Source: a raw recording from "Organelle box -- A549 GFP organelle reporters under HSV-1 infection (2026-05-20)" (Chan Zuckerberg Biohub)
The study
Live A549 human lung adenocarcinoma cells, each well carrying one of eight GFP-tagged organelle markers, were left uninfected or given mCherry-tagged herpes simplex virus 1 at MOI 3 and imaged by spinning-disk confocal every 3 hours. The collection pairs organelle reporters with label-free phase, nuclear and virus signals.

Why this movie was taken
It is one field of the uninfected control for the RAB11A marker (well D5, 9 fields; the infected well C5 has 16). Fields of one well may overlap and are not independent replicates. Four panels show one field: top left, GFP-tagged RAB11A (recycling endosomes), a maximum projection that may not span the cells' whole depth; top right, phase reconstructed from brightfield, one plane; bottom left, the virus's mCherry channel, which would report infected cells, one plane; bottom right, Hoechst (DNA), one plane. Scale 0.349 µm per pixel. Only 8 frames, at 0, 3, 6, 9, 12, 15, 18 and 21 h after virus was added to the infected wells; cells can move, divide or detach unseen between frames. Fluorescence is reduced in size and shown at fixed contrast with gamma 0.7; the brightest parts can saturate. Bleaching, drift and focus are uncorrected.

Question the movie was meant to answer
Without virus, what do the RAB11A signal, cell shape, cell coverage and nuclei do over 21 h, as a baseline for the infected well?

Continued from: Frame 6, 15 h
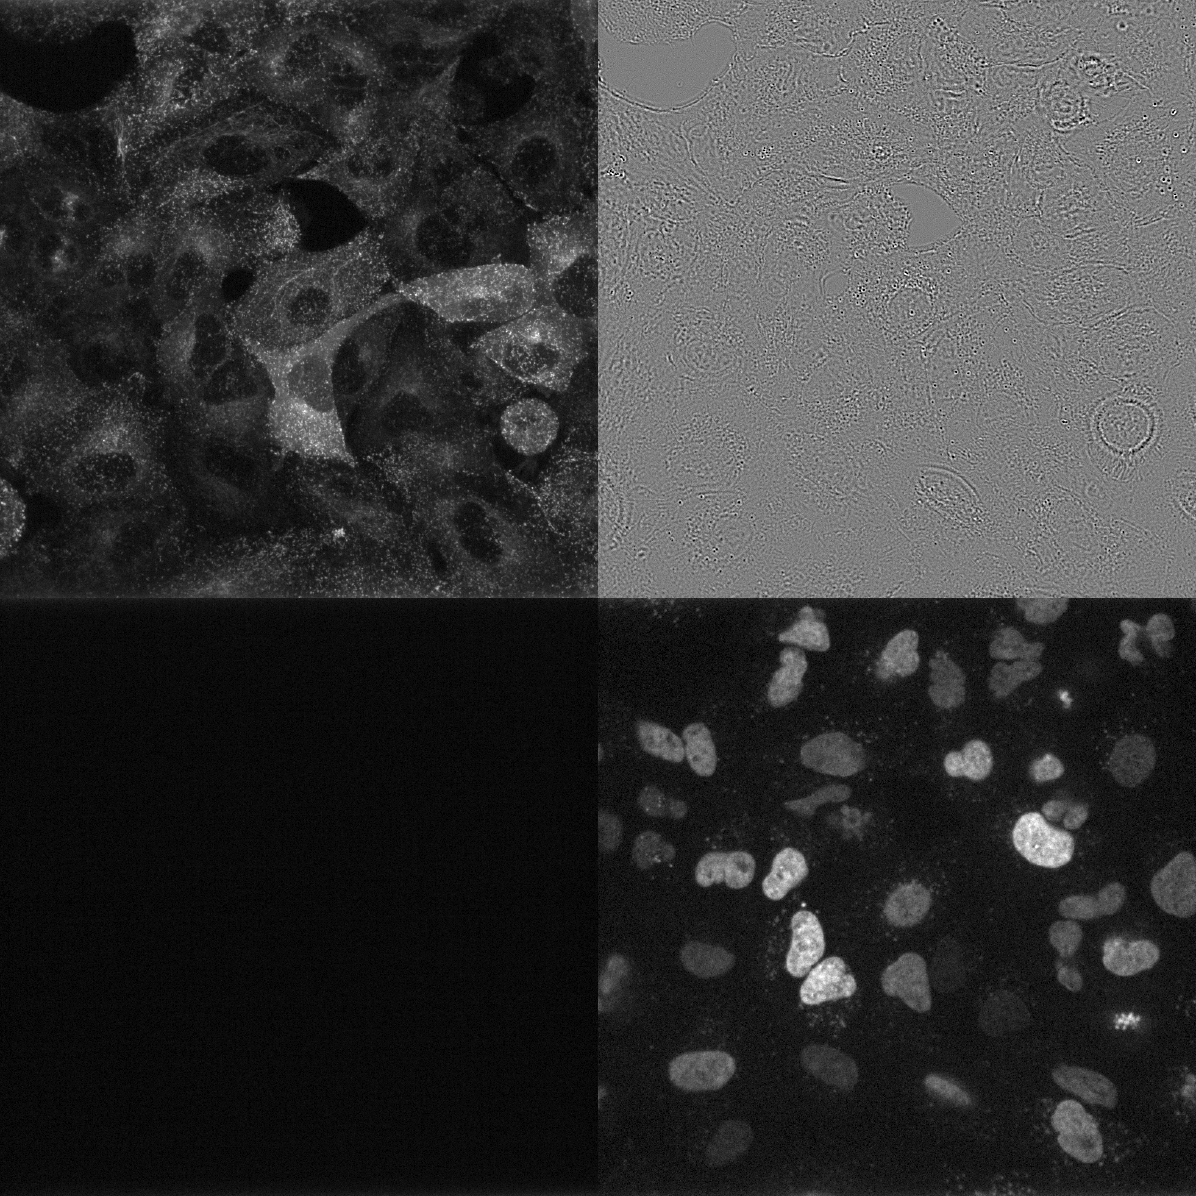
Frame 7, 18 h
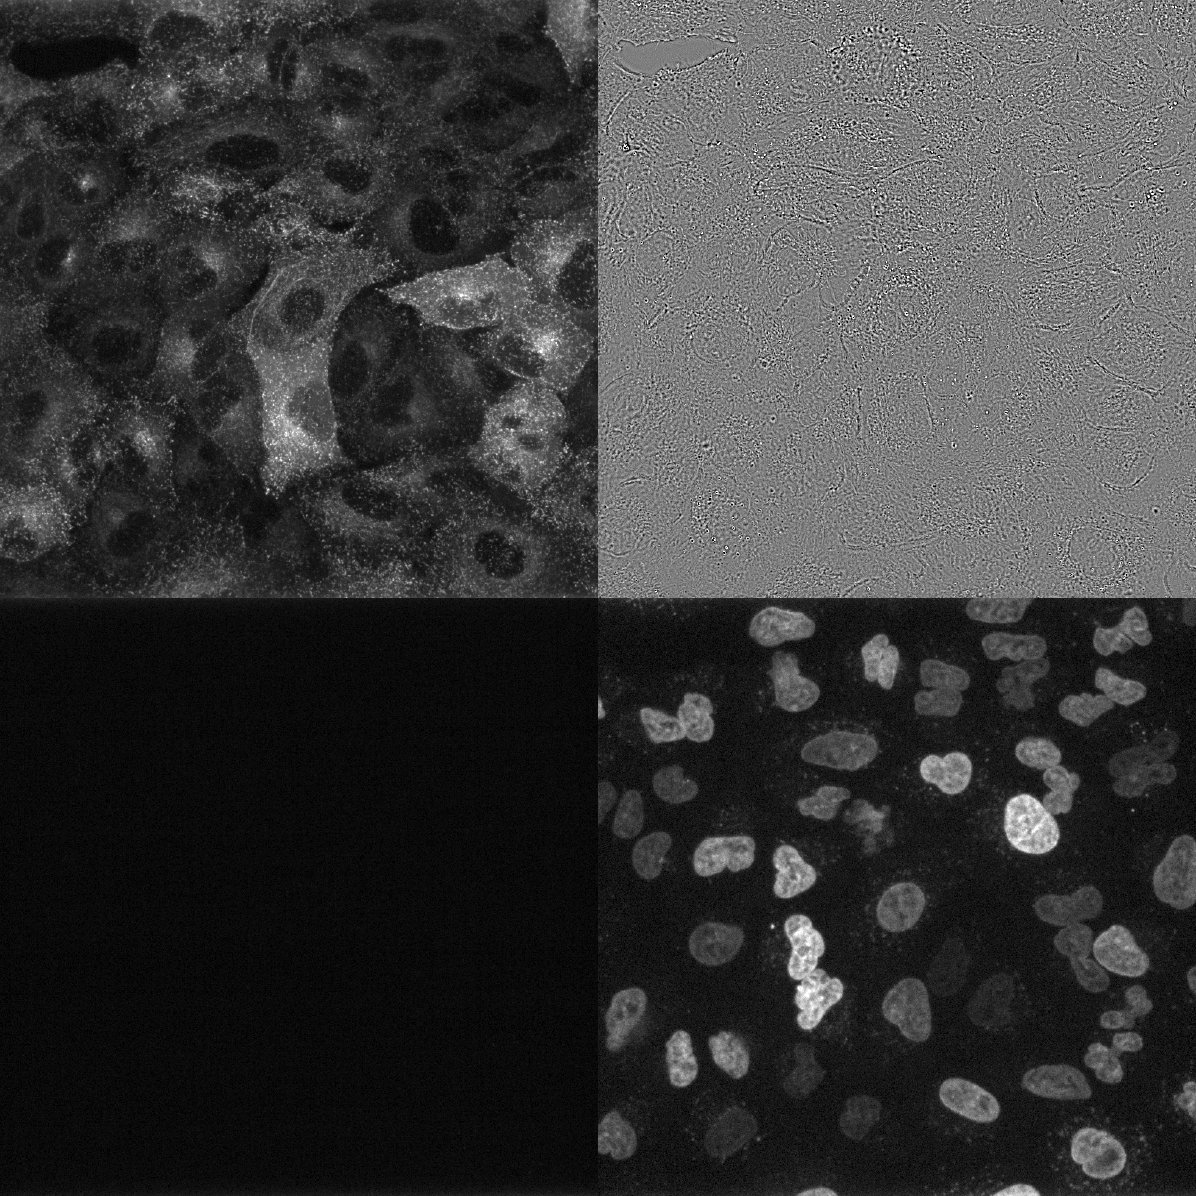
The migrating and dividing cells have nearly finished the sheet. Cell margins have met across the main hole and its tiny companion, and the upper-left gap is now a narrow slit; about 1% of the field is bare.

Division is widespread. A lower-left nucleus, two nuclei near the top and a dim one at the upper right have each become a close pair. The condensed mass near the top right is replaced by a close pair of decondensed nuclei in spread cytoplasm, so it was probably mitosis rather than death. The lower-right metaphase cell has respread, and four small nuclear lobes lie where its plate was. They fall into two groups with a row of RAB11A puncta between them, as expected of two deeply lobed daughters on either side of a new border. RAB11A also lines the narrow gap between the nuclei of other new pairs, suggesting endosomes or membrane at the border between sisters.

Juxtanuclear RAB11A clusters are still present in many cells, including beside both nuclei of the left-hand pair that had probably divided by 15 h. They are no more common than in earlier frames, so the crowding of the sheet has not visibly driven clustering. Many nuclei look indented, possibly from crowding, though sharper focus than at 15 h exaggerates this. mCherry remains absent.

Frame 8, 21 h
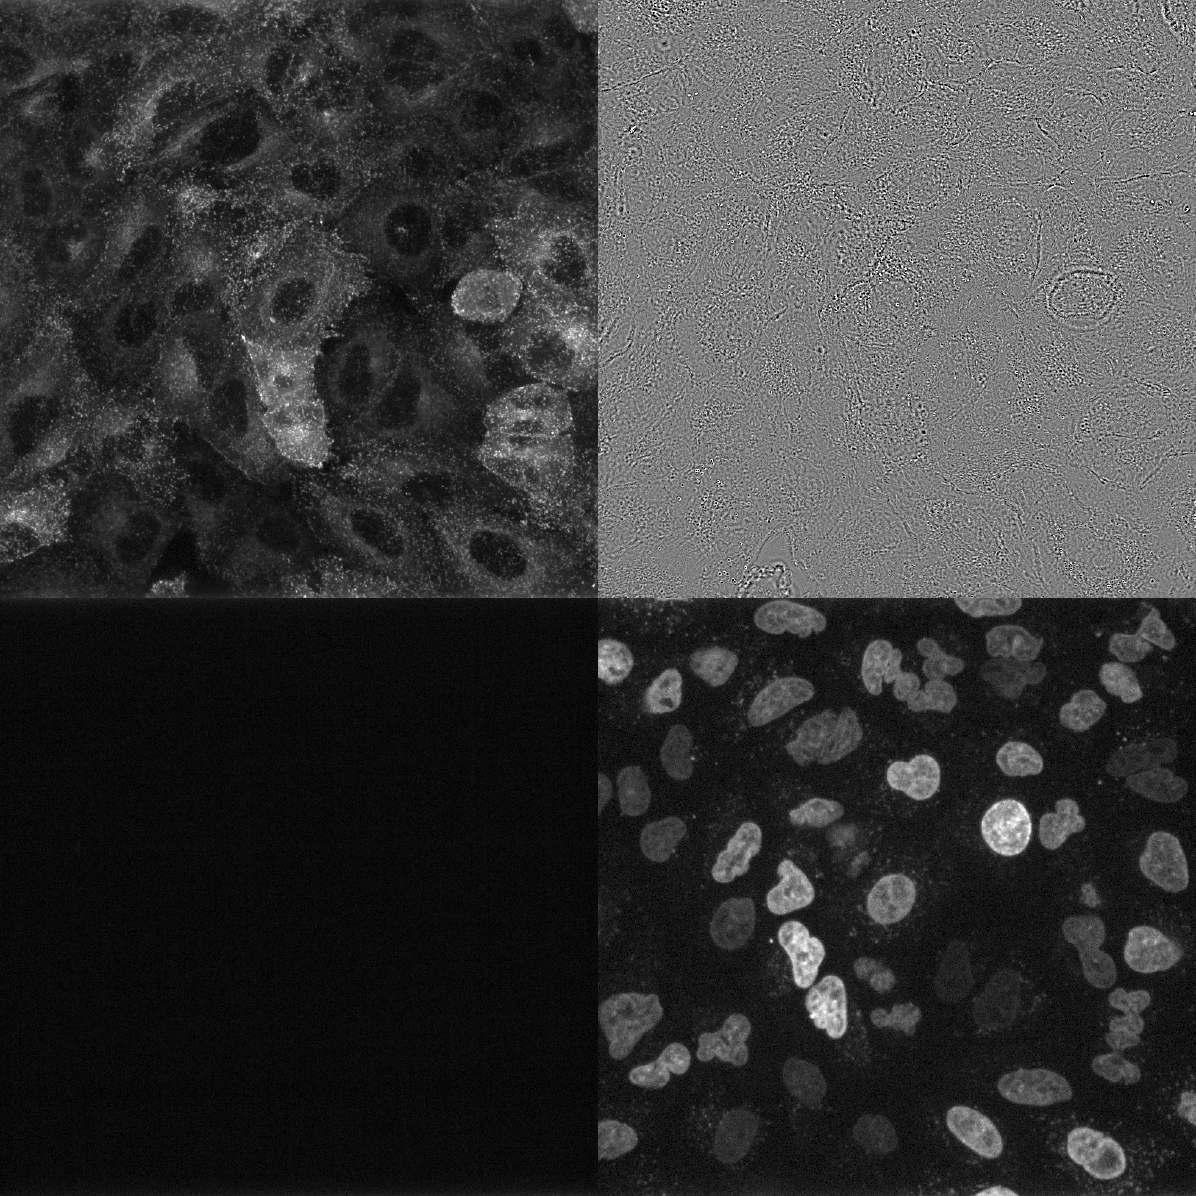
The uninfected cells have made the sheet nearly confluent. Cells have moved in over the upper-left gap, though at the bottom edge a contracted cell leaves a small new opening, so coverage still fluctuates as cells pull in.

Division continues. In the lower of the two bright central cells, which held a juxtanuclear RAB11A cluster at 18 h, two small lobed nuclei replace one. That cell had carried its cluster since 0 h. Just right of centre, another cell with a cluster has rounded up, and its endosomes are now spread as puncta. It is probably in mitosis, but only a small, dim chromatin mass lies in the DNA plane, so death remains possible. The lower-right pair now shows a clear RAB11A-lined border between its two groups of nuclear lobes, with a notch where that border reaches the cell edge. Cytokinesis therefore probably succeeded and left two daughters with deeply lobed nuclei; how evenly the chromosomes were shared cannot be told here.

Clusters have weakened in several cells that kept their nuclei, including the left-hand daughters, while others hold theirs, so clustering is reversible and not tied to division alone; focus may contribute.

mCherry remains absent, so RAB11A clustering and dispersal, rounding, and lobed nuclei cannot by themselves be read as infection effects.

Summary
A549 cells filled a gapped sheet by crawling, spreading and dividing while their RAB11A recycling endosomes were repeatedly rearranged. At 0 h, cells surrounded a large gap, with RAB11A puncta mostly dispersed to their edges, clusters in several cells and strands in two. By 3 h, advancing margins had enclosed the gap without evident division. Migration continued as paired nuclei appeared by 6 h, anaphase by 9 h, metaphase plates at 12 and 15 h, and several new pairs at 15 and 18 h. Mitotic cells rounded on retraction fibres and their daughters usually respread by the next frame. The main gap was small at 15 h and gone by 18 h; the sheet was nearly confluent at 21 h.

Juxtanuclear RAB11A clusters were present in many cells throughout. Some lasted from 0 h until mitosis, star-shaped foci appeared in others at 9 h, and several weakened by 21 h. RAB11A was dispersed in rounded cells at 12, 15 and 21 h. Since RAB11A endosomes ride microtubule motors in other cells, changing transport toward a centrosome probably explains the foci, but neither structure was labelled.

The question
The movie answers partly. Coverage is clear: the bare area fell from about 26% of the field at 0 h to 14% at 6 h, 8% at 12 h, 1% at 18 h and 0.5% at 21 h. Two other fields of this well closed similarly, whereas one infected field examined went from about 19% to 55% bare. Cells rounded and respread (12, 15 and 18 h), and visible nuclei rose from roughly 35 to 55, approximate because lobes confuse counting and cells entered the field. Nuclei were often lobed from the start. RAB11A changed distribution within cells and varied severalfold between them, but clustering did not become more common as the sheet closed. Total abundance is not resolved, given uncorrected bleaching, focus (15 h is softer) and crowding. mCherry stayed absent. Clustering, rounding or lobing alone therefore cannot indicate infection. One field at 3 h intervals gives neither rates nor well-to-well variation.

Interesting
1. Long-lived RAB11A clusters dispersed in mitosis and reappeared in daughters. The lower-right cell held one from 0 to 12 h and lost it at metaphase (15 h); the left-hand cell held one from 0 h, and both probable daughters had clusters at 15 and 18 h. At 9 h a star already lay beside a telophase nucleus, matching the return of the RAB11 effector FIP3 to the centrosome as HeLa cells leave metaphase (PMC3310825). Because a neighbour kept its cluster without dividing, clusters do not predict division. The pattern is moderately certain, its cause uncertain. Image every 5 min with centrosome and cell-cycle reporters.

2. The lower-right metaphase cell (15 h) gave two groups of nuclear lobes at 18 h, separated by a RAB11A-lined border that was clear by 21 h. Two deeply lobed daughters are likely, so lobing need not mean failed cytokinesis; unequal chromosome sharing is not excluded. Loss of Rab11a raises binucleate cells in HeLa (PMC8933627), so whether the tagged protein disturbs division is worth testing against untagged cells, using membrane and histone markers in 3D.

3. One cell beside the gap carried RAB11A strands (0 h), curled them around its nucleus (6 h), formed a star (9 h) and, in its probable daughters, a network (12 h). Its neighbour likewise had strands at 0 h, a star at 9 h and strands at 12 h. Endosomal tubules could remodel this way, though folded membrane could mimic the strands and the first cell's nucleus looked two-part from the start. Confidence is low; test with membrane and microtubule labels, transferrin uptake and super-resolution imaging.

